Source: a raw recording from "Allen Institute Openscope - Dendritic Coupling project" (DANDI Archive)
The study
Awake head-fixed mice, free to run on a wheel, watch Gabor-patch sequences and natural movies whose patterns are violated in later sessions. The collection was made to ask whether coupling between apical dendrites and cell bodies depends on how well visual input matches predictions.

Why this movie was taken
It samples a session without violations. Female Rbp4-Cre;Camk2a-tTA;Ai93 mouse, 86 days old, posteromedial visual area; GCaMP6f in layer 5 pyramidal neurons brightens as calcium rises. Two planes recorded simultaneously: left, nominal 28 µm, aimed at apical dendrites; right, nominal 343 µm, aimed at cell bodies. A bright cell can ghost at the same spot in the other panel. Blank screen 0 to 9.9 s; then Gabor sequences to 50.1 s (four 0.3 s images, 0.3 s blank, repeating every 1.5 s). Mean running speed was 15 to 46 cm/s at 0 to 5, 7.5 to 10 and 17.5 to 20 s, 0 to 5 cm/s otherwise until 30 s, 45 cm/s at 30 to 32.5 s, then 19 to 29 cm/s. Motion-corrected and denoised by the authors; three raw frames (9.5 Hz) averaged per frame, about 0.31 s, blurring faster changes. Fixed contrast set separately per panel, gamma 0.7; scale not recorded.

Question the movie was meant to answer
Does fluorescence in either plane change with the visual stimulus or running, and how does activity in the two planes compare?

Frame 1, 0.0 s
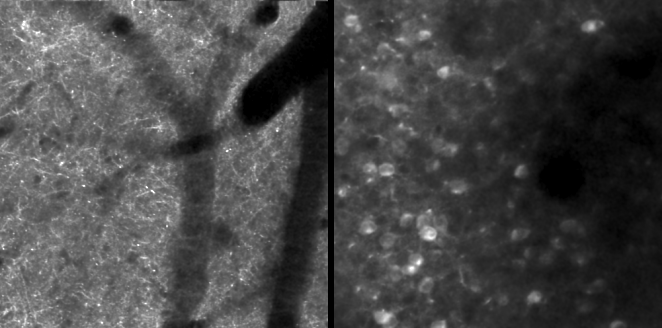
Layer 5 pyramidal neurons span the cortex. Their cell bodies sit deep, and each sends an apical dendrite upward to branch into a tuft near the surface. In other work, feedback from higher areas and thalamus reaches the tuft, while inputs nearer the soma largely drive spiking. Back-propagating spikes and dendritic calcium spikes link the two compartments, and the experiment asks whether that coupling depends on how predictable the visual input is. GCaMP6f reports calcium, so it follows spiking only indirectly and slowly.

In the superficial plane, tuft branches weave a dense mesh of fine processes and bright points, probably with some axons; none can be traced to a particular soma. Unlabelled blood leaves the surface vessels dark. In the deep plane, many somata appear as rings because the sensor is largely excluded from the nucleus; a few are bright and more filled. Cells look sparse and dim on the side beneath the large vessels, probably because blood absorbs and scatters light, so dimness there need not mean silence.

The mouse is running before a blank screen, so activity now cannot be driven by the patterned stimuli. One frame cannot separate high calcium from strong expression, so these brightnesses serve only as a baseline.

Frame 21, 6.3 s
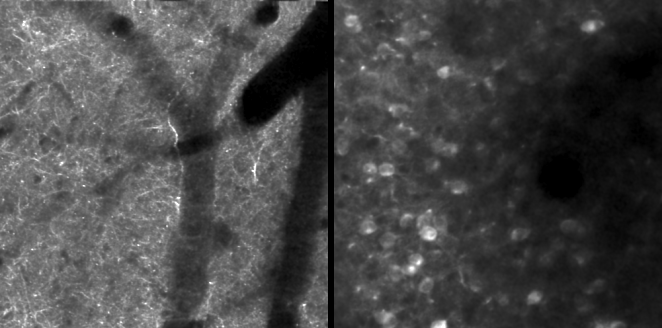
Layer 5 neurons are active without any patterned stimulus, in brief, sparse calcium events. The largest one in the tuft plane peaks at 6.0 s, when several separated branch groups light together: a winding branch beside the central vessel with its continuation farther along, a process across that vessel, and others toward the field's edge. They begin to rise at 5.7 s, are already fading at 6.3 s and are lost in the mesh by 6.6 s. In other work on V1, most layer 5 tuft transients spread through the tuft and few stay in one branch (PMC6974354), so a burst or dendritic spike engaging one neuron could explain this group, though several cells may contribute. Smaller groups of short segments flashed at 2.2 and 5.4 s.

Among the somata, the one beside the large dark vessel fades within the first second, so its opening brightness was at least partly calcium. Another flares at 2.2 s and one brightens at 4.1 s, both briefly, while a soma at the field's edge is bright from about 5 s. A second deep structure at that edge lights only at 6.0 to 6.3 s, in step with the tuft event, but no trunk shows that it is the parent.

The mouse slows after 5 s, but these scattered events show no clear field-wide response to running.

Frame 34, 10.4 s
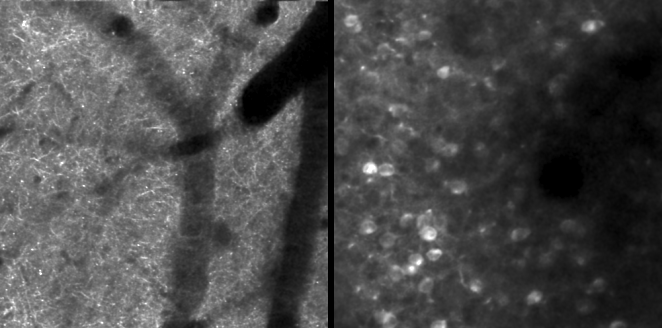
Both planes respond as the Gabor sequence begins. From 10.1 s the whole labelled tissue brightens, by 10.4 s reaching about 12% above its preceding displayed level in the deep plane and 6% in the tuft mesh. The rise is much smaller over dark vessels, so it comes from labelled processes and not from screen light. Three somata stand out against it: the outer cell of a neighbouring pair, one beside the brightest cluster, and one farther down. Visual drive of many cells and fine processes is the likely cause. The mouse also stopped running at about this time, but its stop near 5 s brought no such rise. No single branch flares in the tuft plane.

Earlier events arose without a stimulus. At 6.9 s, with the mouse nearly still, two somata flared together as several tuft segments lit. That timing fits somatic bursts engaging the tuft, but no connection is visible. The segments were dark again by 7.6 s, while the somata faded over 1 to 2 s, perhaps because thin dendrites clear calcium faster or their events were smaller.

Another branch lit at 9.1 s without an obvious somatic partner. The running bout from 7.5 to 10 s brought no field-wide brightening, weakening the case for uniform running-driven activation.

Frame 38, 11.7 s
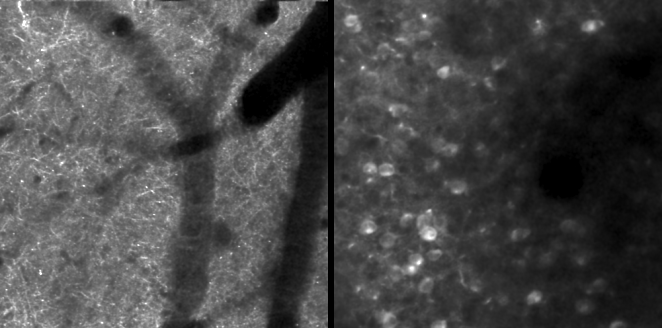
The response to the first Gabor sequence subsides within about a second: the field-wide brightening peaks at 10.4 to 10.7 s and is nearly gone in both planes by 11.7 s. Its somatic responders decline with it. The outer cell of the pair stays bright at 10.7 s but drops sharply by 11.0 s, and the soma beside the cluster also dims; their spiking probably stopped, letting calcium pumps clear the cytosol. A different few then become active. A soma to one side of the bright cluster rises at 11.0 to 11.3 s, a cell higher in the field brightens briefly at 11.0 s, and another near the shaded side appears at 11.3 s. This turnover could reflect tuning to successive images, but spontaneous activity would look similar.

In the tuft plane, a branch and nearby fine segments at the field's corner light up at 11.7 s. The soma at the matching deep position does not brighten, arguing against ghosting; neither does any visible link identify its parent cell.

The second sequence begins at about 11.4 s without a comparable early rise, perhaps because the response adapts, but 0.3 s is too short to judge. The mouse is nearly still, so running does not explain these new events.

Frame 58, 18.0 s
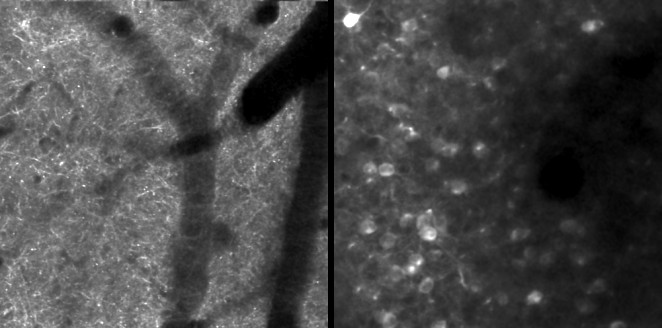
Layer 5 cells keep taking turns, and at least one does so in step with the images. The soma beside the bright cluster, a responder at the first onset, flares again at 12.9 to 13.2 s and at 14.5 to 14.8 s. Each rise falls within about half a second of a sequence start, in three of the first six sequences, as expected of a tuned but unreliable visual response. The other two first responders do not repeat. A soma near the shaded side flares at 14.5 s and has dropped back by 15.8 s, which suggests a short burst.

A clear compartment pairing comes at 17.3 s. A deep cell just above the neighbouring pair flares as several tuft branches light above and around it; the branches are nearly dark by 17.7 s, while the soma fades over about a second. One neuron bursting into its tuft would do this, though no trunk is visible. At 17.0 s a process already faintly visible in the deep plane also lights, with no adjoining soma, so it is probably a dendrite of a cell outside this plane.

The corner soma brightens modestly at 15.8 s and saturates from 17.7 to 18.0 s along with a short attached process, consistent with a strong burst invading a proximal dendrite. No tuft flare accompanies it. Running resumed around 17.5 s, but few other cells join in.

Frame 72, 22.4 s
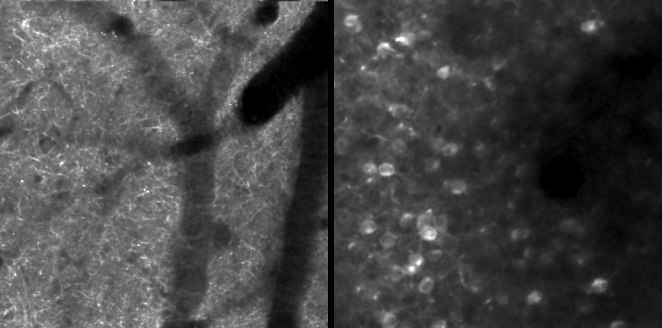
Layer 5 spiking keeps passing among small groups of cells, both while the mouse runs and after it stops. The corner soma dims gradually from 18.6 s to below half its peak by 19.9 s, so its burst has probably ended and calcium is being cleared. Well below the bright cluster, another soma flares by 19.5 s, stays bright at 20.2 s and then declines. At 19.9 s clustered tuft points flanking the large vessel and a separate branch light as two other somata rise.

With the mouse nearly still, a sequence of somata then follows. One cell of the neighbouring pair saturates at 21.4 s, hiding its nucleus, with almost no tuft response. As it fades at 21.8 s a soma near the top brightens, and a neighbouring soma peaks at 22.1 s, when a short tuft branch lights near its overlying position. Both top somata are still decaying at 22.4 s as a soma low on the shaded side rises. The order suggests cells driven by different moments of the sequence, though one pass cannot establish it.

At 18.6 s a tuft branch at the field's edge lights while a short deep process also flashes; both are back to dim by 19.5 s. They occupy different positions, so ghosting is unlikely, but coincidence alone cannot link them.

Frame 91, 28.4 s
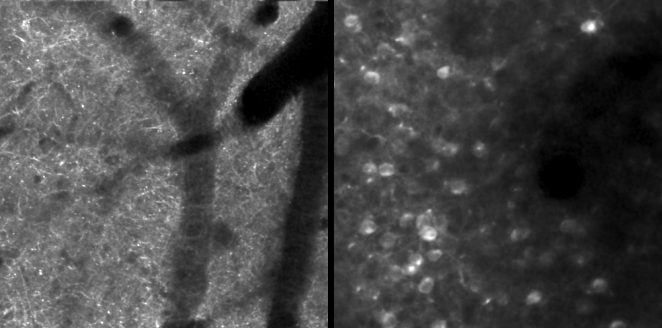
A broad tuft event dominates this interval although the mouse is nearly still. At 24.6 s about ten separated branch segments light together on both sides of the central vessel, and several remain at 24.9 s before most fade by 25.2 s. Fine deep processes on the shaded side light with them, including one reaching the soma beside the shaded region; that soma itself fills only at 25.2 s. Dendritic calcium arriving before the somatic flare would fit a tuft-led event, but the soma may lag because calcium rises more slowly in a large volume, and more than one cell may be involved. The soma stays bright through 28.4 s, from continued spiking or slow clearance.

At 25.5 s the cell just above the neighbouring pair flares while the branches seen with it at 17.3 s light again. This repeat makes a shared neuron likely.

A soma near the top peaks at 23.3 and again at 24.9 s, one sequence apart and close to the sequence boundary both times, as at 21.8 s. Three events at a similar phase point to image-locked drive. Another soma flares at 24.3 s, and by 28.4 s two more are rising.

At 27.4 s a long tuft branch lights briefly as a small deep structure flashes at the field's edge. Their positions differ, so ghosting is unlikely, but their relationship is unknown.

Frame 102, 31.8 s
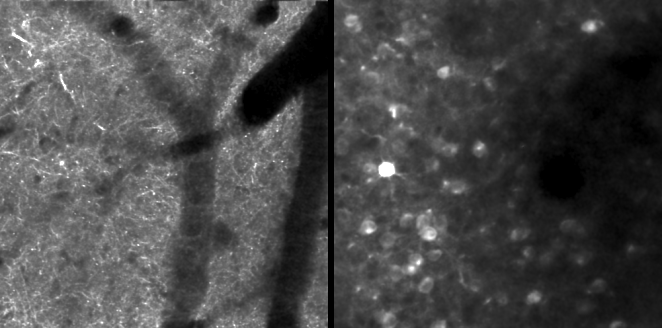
One layer 5 neuron fires what is probably a strong spike burst as a group of tuft segments lights. One cell of the neighbouring pair is still a ring at 31.2 s but saturates by 31.8 s, its nucleus hidden and thin proximal dendrites visible, while its neighbour stays near baseline. In the tuft plane, several separated segments brighten together above this part of the deep field. Their owner is uncertain. The same pair cell saturated at 21.4 s without these segments, and a short deep process a little higher lights at 31.8 s too, so a second neuron with a dendrite passing there could be the parent.

Compartments also act without obvious partners. Clustered bright points flanking the large vessel light at 29.0 s and stay bright for nearly a second, at sites that also lit at 19.9 s. The soma near the top and a thin deep process rise at 29.3 s, and two other somata at 29.6 s, but none overlies these points.

A central soma rises in the middle of several sequences, at 28.7, 30.3 and most strongly at 31.2 to 31.5 s, then declines. Fast running from 30 s brings no abrupt field-wide rise.

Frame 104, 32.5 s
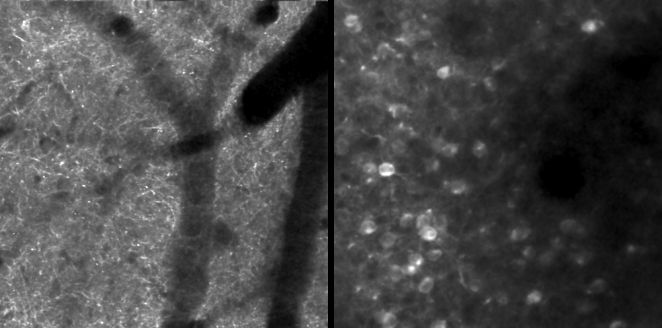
The large burst has probably ended, and calcium is now falling in both compartments while the mouse still runs fast, so running alone does not sustain it. The active cell of the pair is still nearly as bright at 32.2 s, but by 32.5 s it is a bright ring again with fainter proximal dendrites. The neighbouring cell hardly changes.

The scattered tuft segments fade together, several still lit at 32.2 s and most back in the mesh by 32.5 s. Their shared rise and fall fits one neuron, though synchronised cells could do the same. The short deep process dims on the same schedule and is dark by 32.5 s, whereas the pair cell remains bright then. The process is therefore at least as good a candidate for the segments' parent. If the pair cell is the parent instead, its thin dendrites must clear calcium faster than its soma.

A compact spot almost above the pair cell also disappears. It was lit when this cell saturated at 21.4 s as well. It is smaller and slightly offset, so it may be this cell's dendrite seen end-on, but ghosting cannot be fully excluded there.

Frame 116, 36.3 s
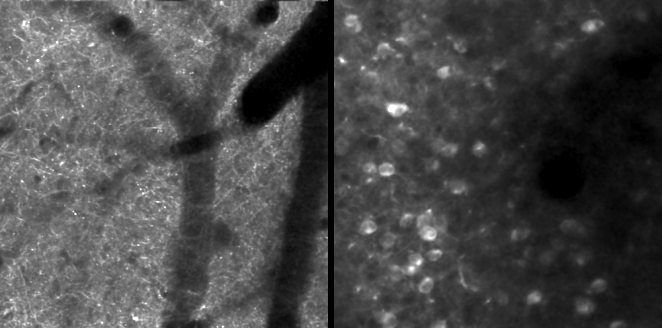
Two strong events with tuft engagement occur within a second. At 33.1 s a soma to one side of the bright cluster saturates, hiding its nucleus, as short tuft segments light around the overlying position. By 33.4 s those segments have nearly gone, while the soma takes about a second to fade, again fitting faster dendritic clearance. The segments are offset from the soma, making ghosting unlikely, but no trunk proves they share a cell.

The wider event follows. At 33.7 s two tuft branches at the upper vessel light, and by 34.0 s further segments join on both sides of the central vessel before all fade by 34.7 s. A bright point near the dark deep region rises, peaks and falls with them. It is round and narrow, as an apical trunk in cross-section would be, so it may carry calcium to or from this tuft.

Coupling looks variable. The pair cell saturates again at 34.7 s, and other somata flare at 35.6 and 36.3 s, without a comparable tuft response, while a tuft segment lights at 35.0 s without an obvious somatic partner. Weaker bursts, or tufts outside the plane, could explain this. The central soma rises at 33.1 and 34.7 s, both about 0.7 s into a sequence, hinting at image-locked drive as running continues.

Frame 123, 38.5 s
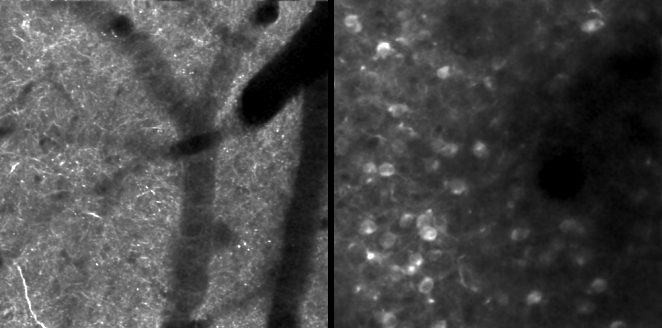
A long tuft branch probably undergoes a whole-branch calcium event, while somatic activity keeps moving between cells. The branch, at the field's corner, is faint at 38.1 s but by 38.5 s is bright along its visible length, as a dendritic calcium spike or strong back-propagation could cause. Its smooth outline favours a dendrite over a beaded axon. Several separate tuft segments light too, so more than one cell may be involved.

At 38.5 s a soma high in the field flares, and a compact deep structure brightens near the branch's position. Its shape and place differ, arguing against ghosting, but either could be a partner or a coincidence. The high soma flared at 20.5, 22.1 and 35.6 s without this branch, each time just after a sequence start as here, so its flare is more likely driven by the images than tied to the branch.

Earlier, the soma flaring at 36.3 s decays over about a second. A central soma and one well below the bright cluster rise at 37.5 s, joined by one near the top corner at 37.8 s, without comparable tuft branch activity; all fall at about the same phase of the sequence. The long branch itself has not lit at earlier sequence onsets, so visual drive is doubtful for it.

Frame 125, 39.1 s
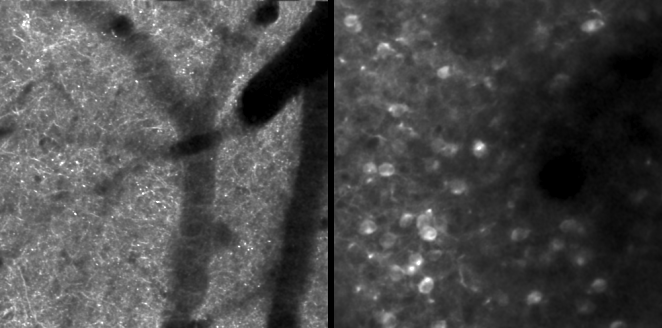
The long tuft branch has cleared most of its calcium within about 0.3 s: it is bright at 38.5 s, only faintly traceable at 38.8 s and almost lost in the mesh by 39.1 s. The other tuft segments fade with it. Such a rapid, shared fall fits a single brief event, not prolonged dendritic activity, but cannot tell a calcium spike from back-propagating spikes.

The two deep candidate partners decay more slowly. The high soma keeps about two thirds of its rise at 38.8 s and a third at 39.1 s, and the compact structure is also still bright at 38.8 s and dimmer by 39.1 s. Both outlast the branch, as somata and thicker processes generally do here, so neither time course identifies the branch's parent.

Somatic firing moves on: a cell well below the bright cluster flares at 38.8 s and is declining by 39.1 s, when the central soma brightens about one sequence after its previous peak. No comparable tuft response accompanies either, so their bursts may not engage the sampled branches. The mouse is still running, and these strong responses remain confined to a few cells.

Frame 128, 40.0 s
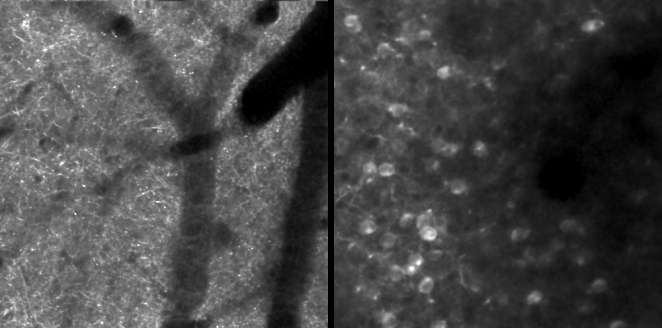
A deep dendrite becomes active while two somatic transients decay. At 39.4 s a winding, branched process lights from the field's edge to just beneath the outer cell of the neighbouring pair. That cell brightens slightly at most, so the process could be its basal dendrite carrying a local event, or belong to a neuron whose soma lies outside the field or plane. Spikes invading from such an unseen soma would look the same.

The process is still traceable at 40.0 s, whereas the long tuft branch cleared within about 0.3 s. Longer firing or a thicker dendrite could explain this, so thinness alone does not set how fast calcium falls. A compact structure at the same edge, higher in the field, flashes only at 39.4 s.

The central soma fades over about 0.6 s, and the soma below the bright cluster drops by 39.4 s. The tuft plane shows no comparable branch event, and the sequence beginning near 39.9 s has evoked no obvious response by 40.0 s.

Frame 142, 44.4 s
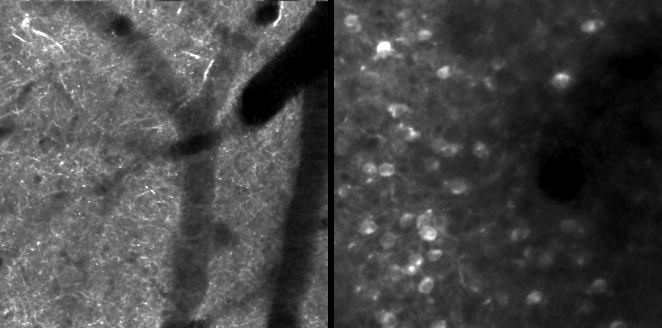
Tuft and soma activity align repeatedly here, as expected if strong bursts engage both compartments. Several tuft segments are already lit at 42.2 s, one almost above a deep cell just above the neighbouring pair. That cell is barely brighter then but saturates from 42.6 s as those segments peak and others join. Dendritic initiation could produce this order, but calcium also rises more slowly in a large soma. The segments are back in the mesh by 43.5 s while the cell remains bright. The same branches lit with the same soma at 17.3 and 25.5 s, at different phases of the sequence, so they very probably belong to one neuron whose bursts are not locked to an image.

At 44.1 s the segments seen at 31.8 s light again. The short deep process lit then too, but the pair cell stays dim, which favours the process's neuron as their parent. At 44.4 s two distant somata, one near the top and one beside the shaded region, flare as separate branch groups light near each overlying position. The upper soma flared with a branch there at 22.1 s.

The central soma flares at 40.7 and 42.2 s, one sequence apart and at its usual phase. It stays dim at 43.8 s, so the response is locked but unreliable. Running continues without field-wide activation.

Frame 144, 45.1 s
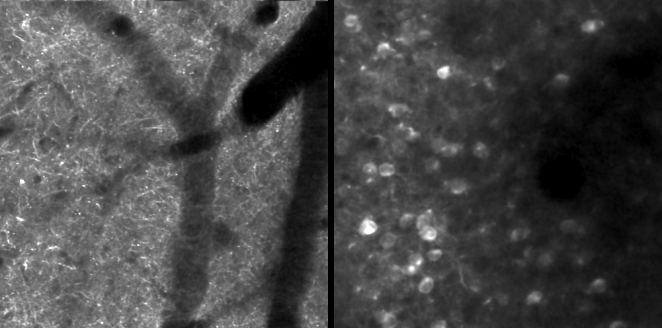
A layer 5 neuron with a probable tuft partner fires again, while the paired events at 44.4 s end. At 45.1 s the soma to one side of the bright cluster saturates, still dim at 44.8 s, and short, scattered tuft segments light around its overlying position. The same cell did this at 33.1 s with the same segments. A repeated pairing makes a shared neuron more likely than coincidence, although the two rises cannot be ordered within one averaged frame. The events lie about eight sequences apart, so they share a stimulus phase, but two bursts cannot establish image locking.

The two earlier branch groups have largely faded by 44.8 s, while their candidate somata dim more slowly. The one beside the shaded region nears baseline by 45.1 s, but the one near the top still holds over a third of its peak, again fitting faster dendritic clearance. A different soma higher in the field brightens at 44.8 s and stays bright without a comparable overlying branch response, so tuft engagement differs between cells or is partly out of plane.

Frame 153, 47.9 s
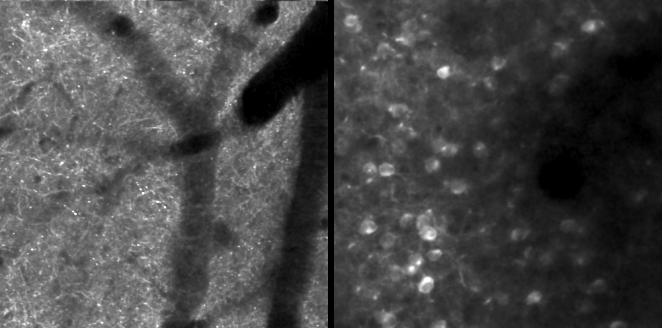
Layer 5 neurons fire in turn, and one strong burst shows that somatic calcium need not come with widespread tuft activity. By 45.4 s the short tuft segments lit at 45.1 s have nearly gone, while their candidate soma stays bright and nears baseline only by 46.0 s. One cell of the neighbouring pair flares strongly at 45.4 s and is a ring again by 46.0 s, with no broad tuft response, as at 21.4 and 34.7 s. Its bursts probably engage few of the sampled branches, and the segments lit during its flare at 31.8 s may belong to another neuron. All four flares come 0.8 to 1.0 s into a sequence, which suggests drive by a particular image.

A soma near the top flares at 45.7 to 46.0 s, close to a sequence boundary as before, and is decaying by 46.7 s. Clustered points beside the large vessel light at 46.3 s without an overlying somatic flare. The central soma brightens at 46.7 s, three sequences after 42.2 s and at the same phase, supporting phase-locked but unreliable drive. By 47.9 s the tuft plane is quiet while a few other somata rise; running continues without field-wide activation.

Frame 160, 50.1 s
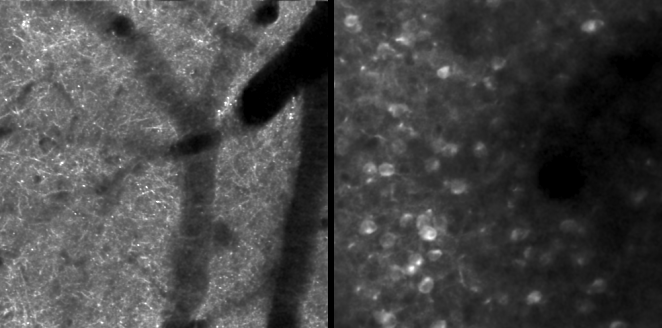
Layer 5 activity ends the sequence period with a few cells and branches active and tuft events only sometimes finding a visible partner. At 48.2 s bead-like strings light beside the central vessel, fade through 48.5 s and are lost by 49.2 s. They could be dendrite or beaded axon. A compact deep structure below the bright cluster rises from 48.2 s and the soma by the shaded region weakly at 48.5 s. The branches that accompanied this soma's stronger flare at 44.4 s stay dark, as expected if weak somatic events fade before reaching the tuft.

Clustered points flanking the large vessel light at 49.5 s and persist to 50.1 s. The same sites lit at 19.9 and 46.3 s and for nearly a second from 29.0 s, so prolonged activity recurs there, perhaps in a beaded axon or a dendrite whose soma lies in the shaded tissue beneath.

The soma beside the bright cluster flares at 49.5 s, early in a sequence as in most of its events, and is fading by 50.1 s. Over the whole sequence period, the labelled tissue in both planes brightens and dims by about 2% at the 1.5 s sequence rate, so the images do drive the population, although weakly after the first presentation. Running continues without a matching field-wide change.

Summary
Layer 5 pyramidal neurons connect deep somata to superficial tufts through apical dendrites, and GCaMP6f reports calcium in both. Under a blank screen, a few somata and branches already fired, including a broad tuft event at 6.0 s. As the first Gabor sequence began, the labelled tissue brightened across both planes (10.1 to 11.3 s, by about 12% deep and 6 to 7% superficially) and three somata flared. Later sequences evoked much weaker field-wide responses, while small groups of cells took turns, several of them at fixed moments in the sequence.

Strong events probably engaged both compartments. One soma above the neighbouring pair flared with the same tuft branches at 17.3, 25.5 and 42.6 s, and another with its own set at 33.1 and 45.1 s. The widest tuft events (6.0, 24.6, 34.0 s) had only tentative partners: a deep edge structure, a soma that filled late with its dendrite, and a trunk-like point. Other bursts lacked tuft responses (18.0, 21.4, 34.7, 45.4 s). Branches usually dimmed before somata, probably through faster dendritic clearance.

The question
Yes for the visual stimulus. Beyond the onset response, tissue brightness in both planes varies by about 2% at the 1.5 s sequence rate, and somatic flares cluster at that rate far beyond random timing. Individual responses are unreliable, and bright tuft branch events are too few to show clear locking. The first onset coincided with the mouse stopping, but similar stops near 5 and 20 s brought no such rise. A recording of the same mouse a day later, stationary, showed neither the onset rise nor clear locking, so the response is not fixed. Running shows no consistent field-wide effect here.

Both planes share the field-wide response, and some somata repeatedly pair with the same branches, but many somatic flares occur without visible tuft activity. Other work on V1 layer 5 cells found nearly all tuft events in the soma, but about 40% of somatic events lost before the tuft (PMC6974354). Without traced trunks these frames fit such asymmetric coupling but cannot measure it, and without violations they cannot test prediction.

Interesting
1. Somata prefer different moments of the sequence: one beside the bright cluster mostly 0.1 to 0.6 s in (a dozen events), a central one mostly 0.6 to 1.0 s, a pair cell 0.8 to 1.0 s (21.4, 31.8, 34.7, 45.4 s), and one near the top at the boundary. Each may be tuned to one image or to elapsed time. Confidence is high for locking, moderate for any one cell. Reorder or omit images, across running states.

2. A soma near the top flared with tuft branches at 22.1 and 44.4 s but not at 20.5, 35.6 or 38.5 s, whereas the cell above the pair had its branches lit in all three flares. Burst strength or dendritic inhibition could gate engagement. Confidence is moderate for the repeated pairings, low for the cause. Trace sparsely labelled cells, image soma, trunk and tuft faster, and silence somatostatin interneurons.

3. Clustered points flanking the large vessel lit at 19.9, 29.0 to 29.9, 46.3 and 49.5 to 50.1 s. They could be a beaded axon, or a dendrite whose parent is hidden by vessel shadow. Confidence is high for recurrence, low for identity. Trace the process and combine glutamate imaging with NMDA-receptor block.

